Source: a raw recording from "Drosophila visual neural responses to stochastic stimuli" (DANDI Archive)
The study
The authors change ion channel expression in single neuron types of the fly motion-detection circuit and ask how the timing of excitatory and inhibitory inputs affects the speed tuning of the direction-selective T4 (light-edge) and T5 (dark-edge) cells.

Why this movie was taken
It is one of many recordings made to compare T4/T5 responses in manipulated and control flies. By its label this female is a genetic control: Mi1 driver, no manipulation. T4 and T5 carry GCaMP6f (brighter when calcium rises), imaged in the optic lobe by two-photon at 930 nm. Left: fluorescence. Right: change from each pixel's 25th percentile (dF/F, -40.6% black to +265.4% white, dim pixels damped). Both are grey-scale with fixed contrast. The session included sine-wave gratings, but what was shown during this clip, and when, is not stored. The clip is the first 780 of 12762 raw frames, 4 averaged per frame (about 0.31 s), 0 to 59.69 s, assuming 13 Hz (a series header says 3 Hz). Smoothing is 1 px; scale and orientation are unknown. Frames appear already motion-corrected, so black margins or jumps may occur; bleaching is uncorrected. Stripes or uniform flicker are probably stray stimulus light. The clip was not chosen for its content and may be uneventful.

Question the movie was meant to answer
Does T4/T5 calcium change during the recording in this control fly, and if so where and when?

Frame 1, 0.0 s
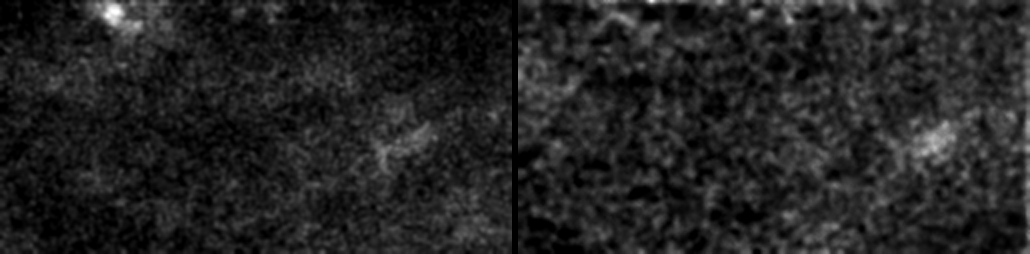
T4 and T5 cells are the first strongly direction-selective neurons of the fly's motion pathway. In other work, T4 dendrites in the medulla combine fast excitation from Mi1 and Tm3 with differently timed, partly inhibitory input from cells such as Mi9, Mi4 and C3, and so respond to moving light edges; T5 does the equivalent for dark edges in the lobula. Both send axons to the four lobula plate layers, one per preferred direction. Opening of voltage-gated calcium channels lets calcium in, and GCaMP6f reports it with a lag of tenths of a second. The study alters channels in single input types such as Mi1 to shift input timing and thus speed tuning; this control should show the unaltered response.

At the start, most of the labelled neuropil rests at low calcium, dim and only noisily above its own baseline. One small, branched patch of processes stands out in both fluorescence and dF/F, so a local group of T4/T5 neurites, probably axon terminals, already holds raised calcium, whether stimulus-driven or spontaneous. The brightest structure, at the tissue's edge, shows little matching dF/F, which suggests dense or steadily bright label rather than a response. The close-up region shows only noise-like grain, with no organised activity.

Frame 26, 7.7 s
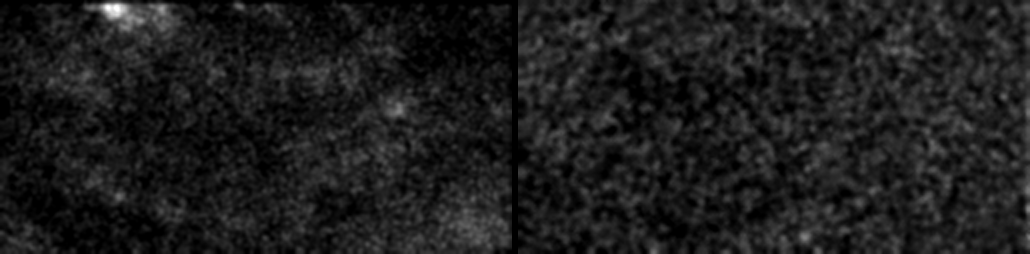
The local group of T4/T5 neurites completes a brief calcium transient and returns to rest. The patch was still rising at the start: it reaches about 165% above rest between 0.3 and 0.9 s, with several separate bright spots and a weaker extension along the adjoining process. It is already falling at 1.2 s, most of it has faded by 2.5 s, and by 3.7 s it is close to the noise. A weaker, diffuse rise to about 50% spans 4.9 to 6.2 s in the same area, but the tissue shifts slightly then, so it cannot safely be called a second response. By 7.7 s no patch remains.

A fall within a second or two fits calcium channels closing as the cells repolarise, followed by calcium clearance and GCaMP6f unbinding. The rest of the neuropil never joins in, so a few neighbouring columns or one layer were probably driven, perhaps by a passing edge, though spontaneous activity is possible. The bright edge structure also shifts a little in the first second, but a sideways shift of that size would change the patch by only about a tenth, so movement in the plane is not the main cause.

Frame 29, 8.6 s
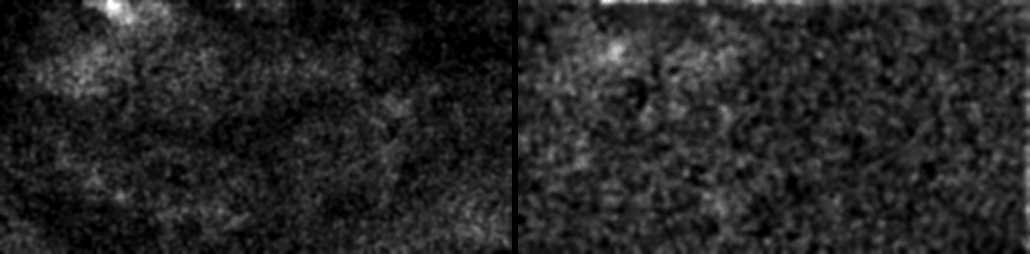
Calcium may be starting to rise in another group of T4/T5 neurites, this time a broad, diffuse stretch of neuropil beside the bright edge structure. A faint patch there strengthens in fluorescence by 8.0 s, with only weak dF/F through 8.3 s. By 8.6 s dF/F is clearly higher, with one compact focus, and a weaker neighbouring area has joined it. The far side of the neuropil stays at noise level, and the steadily bright structure again shows little dF/F, so this is not a general gain in light.

If real, the spread suggests that several neighbouring columns are depolarising and opening calcium channels, perhaps as a moving edge or grating drives their inputs, though spontaneous activity is possible. The tissue probably also moved at 8.6 s: the image margin shifts, so newly focused neurites could explain part of the jump. Whether the signal outlasts that shift will help separate calcium from movement.

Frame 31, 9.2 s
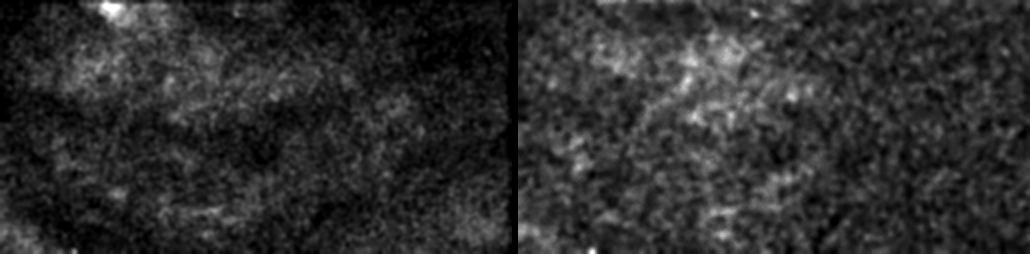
The calcium rise now recruits more T4/T5 neurites, which favours real activity over a single-frame jump. By 8.9 s dF/F is strongest in the area next to the first focus, which had been the weaker one, and separate patches appear across the darker gap. By 9.2 s the signal extends further along the neuropil as a band with several compact spots, and a thinner strand on the opposite side of the gap has also risen. Fluorescence brightens in the same places, while the far side stays near noise and the steady bright structure still shows little dF/F.

Several neighbouring columns are probably being depolarised within a few tenths of a second, as a moving pattern could do. The compact spots may be individual terminals or dendritic branches, and the two bands may be different layers, but neither can be identified here. The image margin shifts again at 9.2 s, so tissue movement may still contribute, and a stimulus cannot be confirmed.

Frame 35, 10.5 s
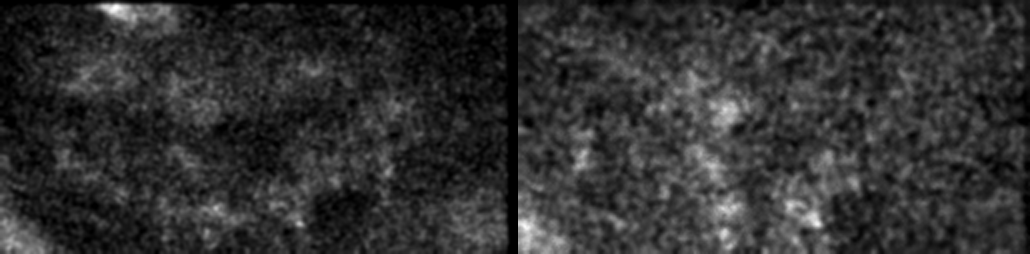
T4/T5 calcium spreads across the gap while most of the first band stays raised. Only the stretch of the band beside the bright edge structure declines, to about half its 9.2 s level by 10.5 s; its middle holds and the part farther along is still rising, with one compact focus on its gap-facing side. Across the gap the branched cluster keeps climbing, and the group beside a dark, unlabelled space, silent at 9.2 s, begins to rise at 9.5 s and is strong at 10.5 s. The far side stays near noise.

The neurites that rose first are probably beginning to clear calcium while others are still being depolarised, as would happen if a moving pattern drove columns or layers in turn, but no stimulus can be confirmed.

The dark space does not itself darken; it stands out because the neurites along its border brighten, so it is not evidence of movement. The corner tissue brightens along with the branched cluster, so it probably contains active neurites too. A change in focal plane cannot be excluded, but the sideways shifts are too small to produce rises of this size.

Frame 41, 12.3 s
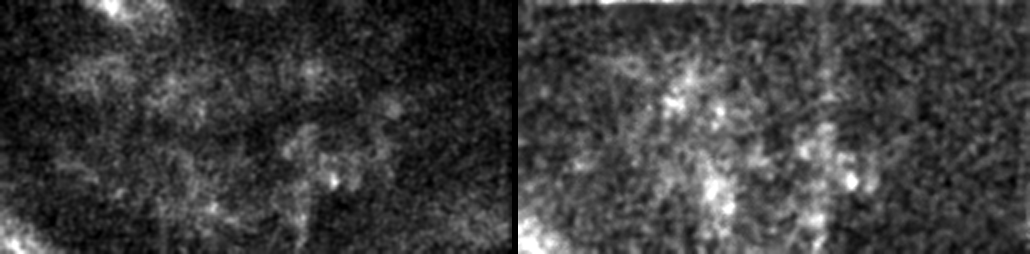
Calcium jumps in several groups of T4/T5 neurites at once, after about a second in which the middle of the first band and the groups across the gap eased without nearing rest. Meanwhile, one compact neurite patch at the corner-tissue end of the opposite strand, raised since 8.9 s, swells on its own schedule from about 150% to 250% above rest at 11.4 s, then settles back by 12.3 s to a level still far above rest. The first band recovers near the bright edge structure at 11.7 s, and its middle strengthens from 12.0 s. At 12.3 s the middle band, the branched cluster and the group beside the dark space are all strong, and neurites along the border of that space nearest the gap leap from about 50% to 180% within one frame. The far side stays near noise.

Staggered local timing suggests different columns or branches opening calcium channels at different moments, possibly as a moving pattern passes; no stimulus can be confirmed. The step at 12.3 s is far larger than the small sideways shifts could cause, but neurites now occupy part of the dark space, so a brief change in focal plane may contribute.

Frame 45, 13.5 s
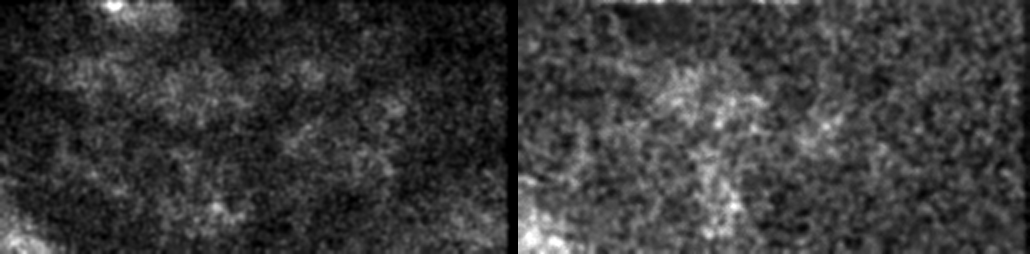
The T4/T5 neurites leave their joint calcium peak in sequence rather than together. In the group beside the dark space, the compact spot that was strongest at 12.3 s weakens first, while neighbouring neurites nearer the gap peak at 12.6 to 12.9 s. These have lost more than half of their signal by 13.5 s, though they are still about 110% above rest. The branched cluster across the gap and the middle and farther first band dim much more slowly, and remain 150 to 200% above rest at 13.5 s.

This staggered decline would fit branches or columns repolarising at different moments, with calcium clearance and GCaMP6f unbinding over several tenths of a second. A moving pattern leaving their receptive fields could cause it, but no stimulus can be confirmed.

The image margin shifts, so some neurites may have left focus. However, the corner tissue stays high with the cluster, as active tissue would, and so does not itself point to movement.

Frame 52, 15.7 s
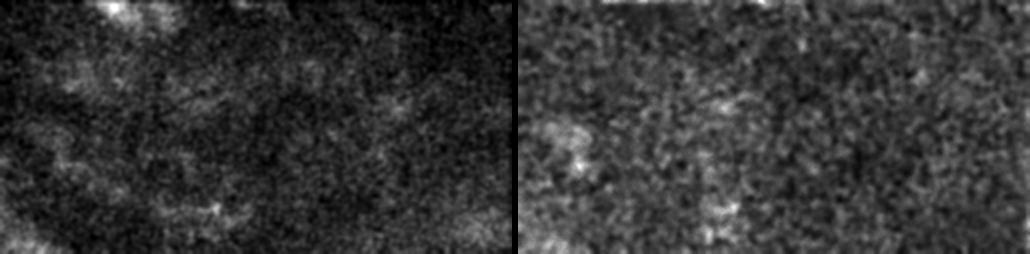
Most T4/T5 neurites move part of the way back toward resting calcium, while one small site stays high. From 13.8 to 15.7 s the first band and the branched cluster lose about a third to a half of their signal, band foci thinning to a few compact spots, but both are still clearly raised. The group beside the dark space returns almost to rest.

Against this trend, the compact patch at the corner-tissue end of the strand across the gap, active since 8.9 s, holds near 150% above rest and strengthens to about 185% at 15.7 s. It becomes conspicuous largely because its neighbours are quietening. The corner tissue dims along with the cluster, so the site does not simply follow a shared shift in focus.

A slow, uneven decline fits waning input, with calcium cleared from branches at different rates, and the lone site probably has a drive of its own, stimulus-driven or spontaneous. A weak, uniform glow has also been building since about 9 s, even over unlabelled tissue. It is probably stray stimulus light; it adds to all signals but cannot create this local contrast.

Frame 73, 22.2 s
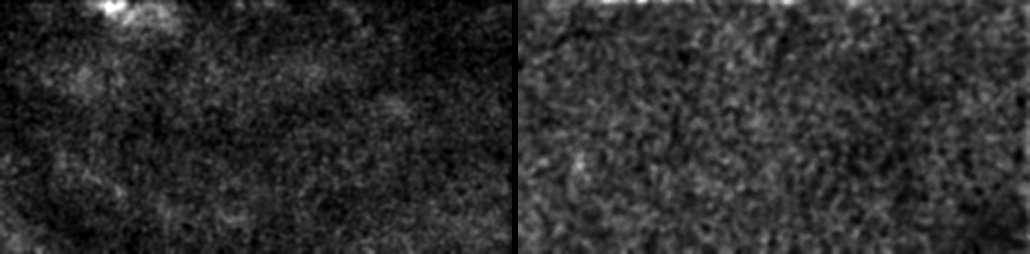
Most T4/T5 neurites sink slowly toward rest, while one small site keeps its calcium high. The branched cluster and the first band are still about 45 to 70% above rest at 18 to 20 s, apart from the weaker stretch beside the bright edge structure, and 20 to 50% at 20 to 22 s, so the widespread activity fades gradually rather than ending at once.

The lone site near the corner tissue shows no such decline. It holds about 140% above rest throughout and dips only in the last frame, at 22.2 s. GCaMP6f normally decays within about a second, so calcium probably keeps entering these few neurites, through sustained depolarisation or repeated brief events. The uniform glow over the whole field also stays at its plateau, so the screen may be steadily bright. A lasting response to steady light would be unusual, since T4 and T5 hardly respond to full-field flashes in control flies [PMC13211874], and persistent local drive or spontaneous activity remain possible.

The spot holds its position while the corner tissue fades. A slow focal change does occur on the far side, where a thin process dims below its own resting level, but the lone site does not dim with it.

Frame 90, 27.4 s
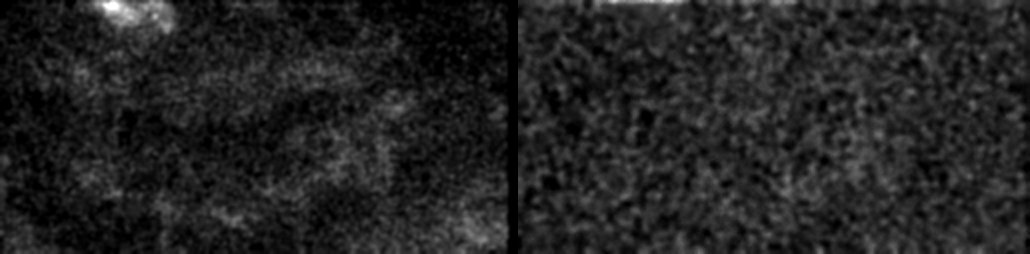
Calcium activity in T4/T5 neurites passes from one end of the neuropil toward the other in about 1.5 s. The lone site near the corner tissue is still strongly active at 23.1 s, and at 24.0 s the strand adjoining it flares to about 100% above rest. At 24.3 to 24.9 s the strand fades while the upper branches of the cluster and compact spots in the farther part of the first band reach about 130%. At 25.2 to 25.5 s small foci appear beyond the gap, among neurites next to the dark space that were also active at 12.3 s. The lone site drops sharply after 24.3 s and is at rest by 27.4 s, when only a faint signal is left in the cluster and at the last foci.

Neighbouring columns are probably being depolarised in turn, as expected when an edge crosses a retinotopic map. This is the clearest evidence so far for a moving stimulus. The uniform glow falls away between 22 and 26 s, so the sweep comes as the light dims, which would suit a dark edge driving T5, though no stimulus can be confirmed. Movement explains the ordered rise and fall poorly. The loss of the lone site's signal with the glow suggests that its persistent activity was tied to the stimulus.

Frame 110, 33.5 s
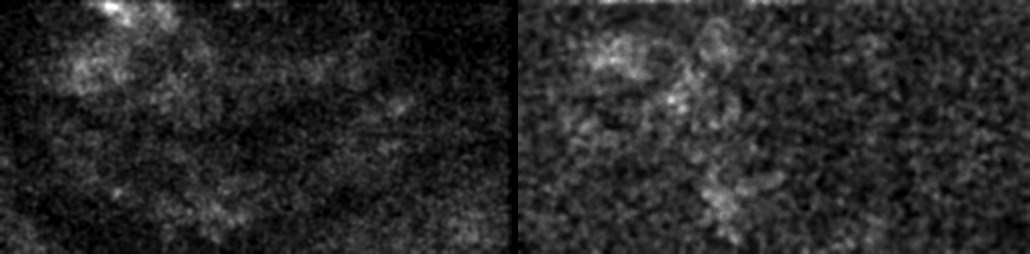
T4/T5 neurites stay near resting calcium for about five seconds, then several groups become active together within about half a second. The last signal of the previous episode, in neurites next to the dark space, shrinks to a small focus at 28.3 s, faint by 29.5 s and lost in noise by 31.4 s, as expected when input ends and calcium is cleared. The neuropil is still quiet at 32.6 s. At 33.2 s the first band begins to rise beside the bright edge structure. By 33.5 s it and the branched cluster across the gap are about 80 to 135% above rest in both fluorescence and dF/F, and the lone site near the corner tissue has risen too, while the far side stays near noise.

These are the places active from 8.6 to 12.3 s, so the same columns have probably been depolarised again, opening calcium channels in their terminals or dendrites. A repeated visual stimulus could do this, but spontaneous activity cannot be excluded. At 32.9 to 33.2 s dim tissue briefly fills the dark space as a streak along its border, probably a short focal movement on that side. It is gone by 33.5 s while the band keeps rising, so it does not explain the onset.

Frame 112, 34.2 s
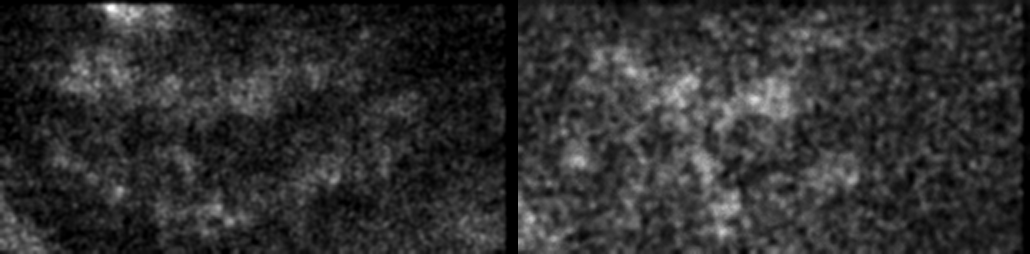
Calcium activity in T4/T5 neurites advances along the neuropil toward the far side, as if successive columns are being depolarised. At 33.5 s the first band is strongest beside the bright edge structure. By 33.8 s compact spots farther along it dominate, and at 34.2 s a new patch, quiet 0.6 s earlier, becomes the strongest, with matching fluorescence. The starting site weakens but is not silent, as expected if GCaMP6f decays more slowly than the drive moves on. Across the gap, the branched cluster persists and a weaker patch appears farther along the same strand at 34.2 s.

Roughly parallel progress in two strands would fit two layers sharing one retinotopic map, probably swept by a moving edge or grating, though the stimulus is unknown. A spot at the opposite end and the corner tissue also brighten, so the pattern is not a simple single front. The image margin shifts at 33.8 s but barely after, making movement a weaker explanation for the patches new at 34.2 s.

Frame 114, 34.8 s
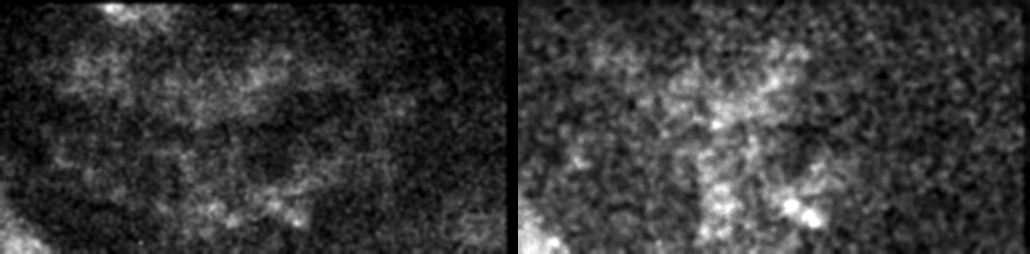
Calcium climbs at the leading ends of both T4/T5 strands together, so the advance continues on the two sides of the gap. The group beside the dark space, weak at 34.2 s, develops an intense compact spot at 34.5 s and is about 220% above rest at 34.8 s, with a second spot beside it. In the same frames the part of the first band farthest along rises to about 185% and the stretch before it to about 240%, while the branched cluster strengthens along its length and a diffuse bridge links it to the band. Only the stretch beside the bright edge structure eases. The true far side stays near noise.

The parallel rise supports neighbouring columns being depolarised in turn across two layers or branches sharing one map, as a moving pattern would do; the intense spots may be terminals or branches with strong calcium entry. The corner tissue brightens in step with the branched cluster, as it did in the first episode, so it is probably active tissue rather than a sign of refocusing. The dark space does not darken; bright neurites now outline it. A small focal shift may still contribute.

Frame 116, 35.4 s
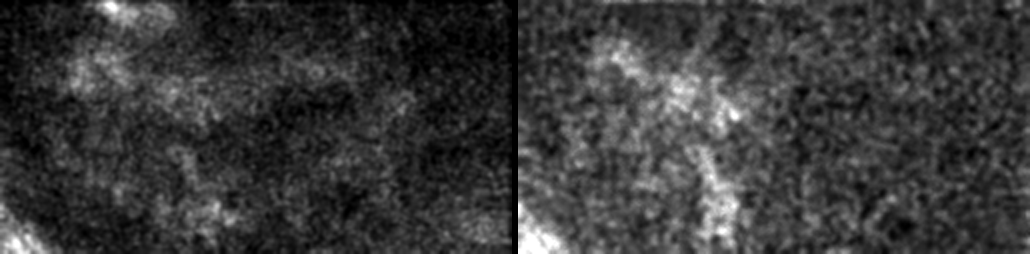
Calcium activity in T4/T5 neurites retreats from the far-side ends of both strands and concentrates nearer the bright edge structure. Across the gap, the two intense spots fall from about 220% above rest at 34.8 s to 40% at 35.4 s, while the neighbouring branched cluster peaks near 35.1 s and persists, with a thin process reaching toward the first band. In that band, the portion farthest along fades as the middle rises at 35.1 s. By 35.4 s the stretch beside the bright edge structure is active again, with matching fluorescence, so its easing at 34.8 s was not lasting.

A pattern reversing direction, or a second grating bar, could depolarise these columns again, but no stimulus can be confirmed. The spots' loss is quick but need not mean that they left focus: the related indicator jGCaMP7f halves in about 0.28 s in fly L2 neurons [PMC10060165], so a sudden end of calcium entry could produce a fall to about a fifth in 0.6 s. The image margin shifts, so some refocusing is possible, but the corner tissue stays high along with the cluster, as active tissue would. The persistent cluster is the firmest sign of sustained calcium entry.

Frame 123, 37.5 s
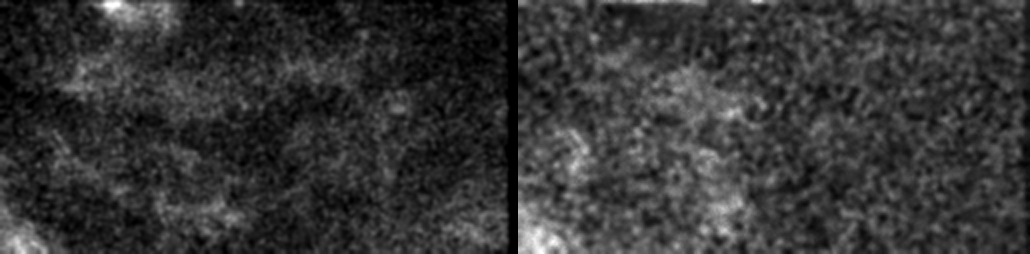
Active T4/T5 neurites begin a slow return toward resting calcium, while a small process on the corner-tissue side steps up and stays high. The first band beside the bright edge structure is strong at 35.7 s, loses its compact foci by 36.3 to 36.9 s and falls to about 60% above rest. The rest of the band and the branched cluster across the gap fade more slowly and are still about 120 to 160% above rest at 37.5 s. This slow, staggered loss fits waning drive, with calcium clearance and GCaMP6f unbinding, better than a sudden shift.

The elongated process, already raised since 33.5 s, jumps from about 130% to 245% at 35.7 s with matching fluorescence and is still near 180% at 37.5 s. It is probably a single branch or a few terminals in which calcium channels keep opening as neighbouring columns quieten, whether stimulus-driven or spontaneous. It lies where the lone site of the first episode lay. The corner tissue weakens with the cluster while the process holds, so the two do not simply brighten together. The image margin shifts and refocusing remains possible. The far side stays near noise.

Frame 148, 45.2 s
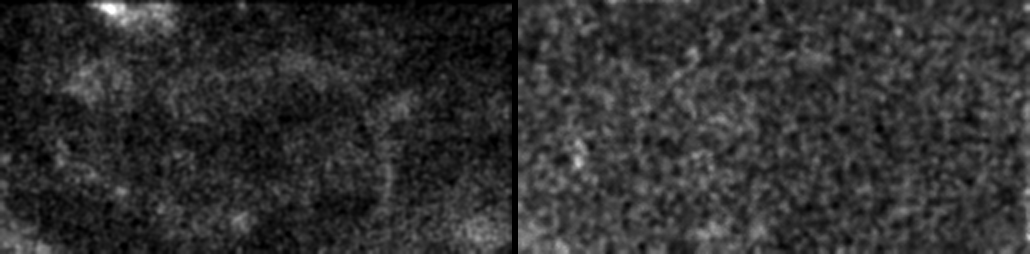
Most T4/T5 neurites sink toward rest without quite reaching it, while one small site on the corner-tissue side keeps its calcium high throughout. The first band and the branched cluster across the gap fall from about 80 to 125% above rest near 38.8 s, apart from the weaker stretch beside the bright edge structure, to a low plateau of about 50 to 85% from 41 s, as expected when strong shared drive ends and calcium is cleared.

The elongated process contracts to a compact spot but holds near 165% above rest, dipping to about 115% only at 45.2 s. It has now been active for more than eleven seconds. GCaMP6f decay alone is far too fast to explain this, so calcium probably keeps entering, through sustained depolarisation or repeated small events. The same site behaved in the same way after the first episode. The uniform glow over the whole field is again at its plateau, as it was then, so the persistence may belong to a particular stimulus phase rather than being purely spontaneous. The corner tissue fades while the spot holds, arguing against a shared focal shift, though slow drift remains possible.

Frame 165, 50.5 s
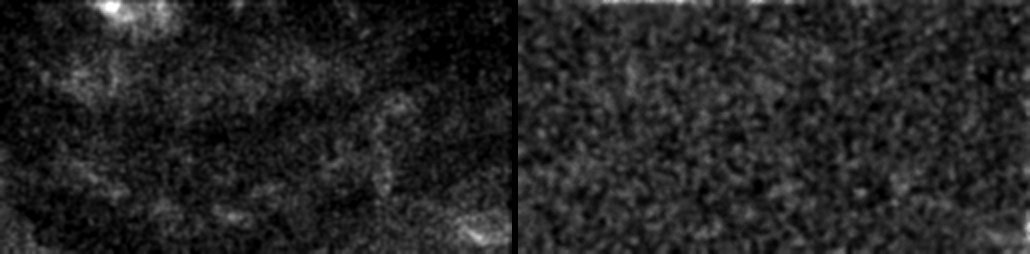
Calcium activity sweeps through T4/T5 neurites toward the lone site, which then fades. The site is still about 140 to 175% above rest up to 47.4 s. A diffuse patch rises in the farther part of the first band at 46.8 to 47.1 s, reaching about 120 to 145%. At 47.4 s it loosens toward the gap, where a compact focus appears, and at 47.7 s the strand adjoining the lone site flares as a chain of bright spots. By 48.0 s the signal is gathered at the site itself, which peaks near 220%, and in the neurites between it and the bright edge structure. The site then falls to about half by 48.9 s and 70% at 50.5 s, above rest but dropping, while a modest signal remains in the band and cluster.

Neighbouring columns are probably being depolarised in turn. The direction is opposite to the sweep of 24.0 to 25.5 s, which started beside this site and moved away from it, yet both came as the uniform glow dimmed. Dark edges moving in opposite directions could do this, but no stimulus can be confirmed. The image margin shifts during the sweep, but movement explains its order poorly. A small focus across the gap, visible at 46.8 s, is clearest from 48.6 to 49.5 s.

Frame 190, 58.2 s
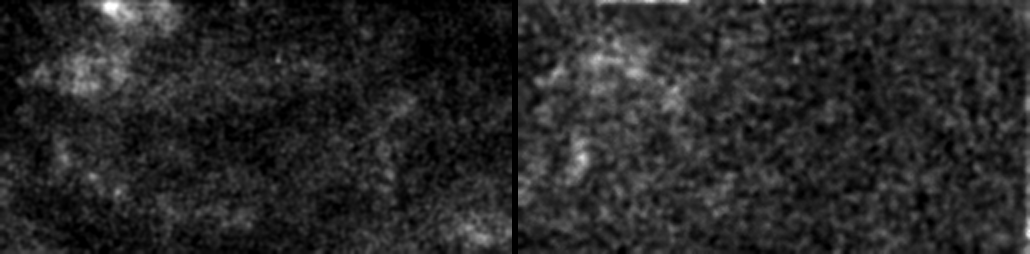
T4/T5 neurites rest near baseline calcium for several seconds, then start a third episode that spreads from one place to others. The lone site's signal drains away by about 52 s, so its persistent drive has ended. The first band beside the bright edge structure begins to rise at 57.2 s and exceeds 100% above rest at 57.5 s. The lone site across the gap follows at 57.8 s, and the middle of the band and the branched cluster at 58.2 s, with matching fluorescence. The far side stays at noise level, and the bright edge structure keeps its outline, so a general light change or large shift is unlikely, though a small focal change is possible.

This is the third such onset in nearly the same place, after about 8.3 and 33.2 s, and the whole activity pattern repeats about every 24.6 s. Two other Mi1 control flies become active within about 1.6 s of the same clip times. Spontaneous activity would not be expected to keep time across animals, so a repeated visual stimulus is very probably depolarising these columns and opening their calcium channels, although what was shown is not recorded.

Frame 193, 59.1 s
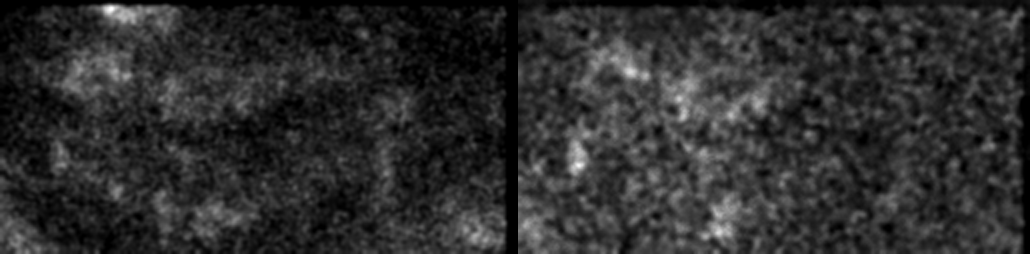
The third episode of T4/T5 activity spreads along the neuropil, as neighbouring neurites are recruited over about a second. In the first band, dF/F beside the bright edge structure peaks near 58.5 s and then eases, while the next stretch strengthens. By 58.8 s a further patch toward the far side has joined, still raised at 59.1 s with matching fluorescence. Across the gap, the lone site stays high, near 200% above rest, and the branched cluster, farther along, rises by 58.5 s and holds. The far side itself stays near noise.

The order and direction resemble the advance from 33.5 to 34.2 s, so columns are probably being depolarised in turn again, with GCaMP6f decay keeping earlier sites bright. This adds support for a repeated moving stimulus. The image margin shifts at 58.8 s, so slight refocusing may contribute, but the farther patch more than doubles, too much for a small sideways shift. The corner tissue brightens along with the cluster, as in the earlier episodes, and is probably active itself.

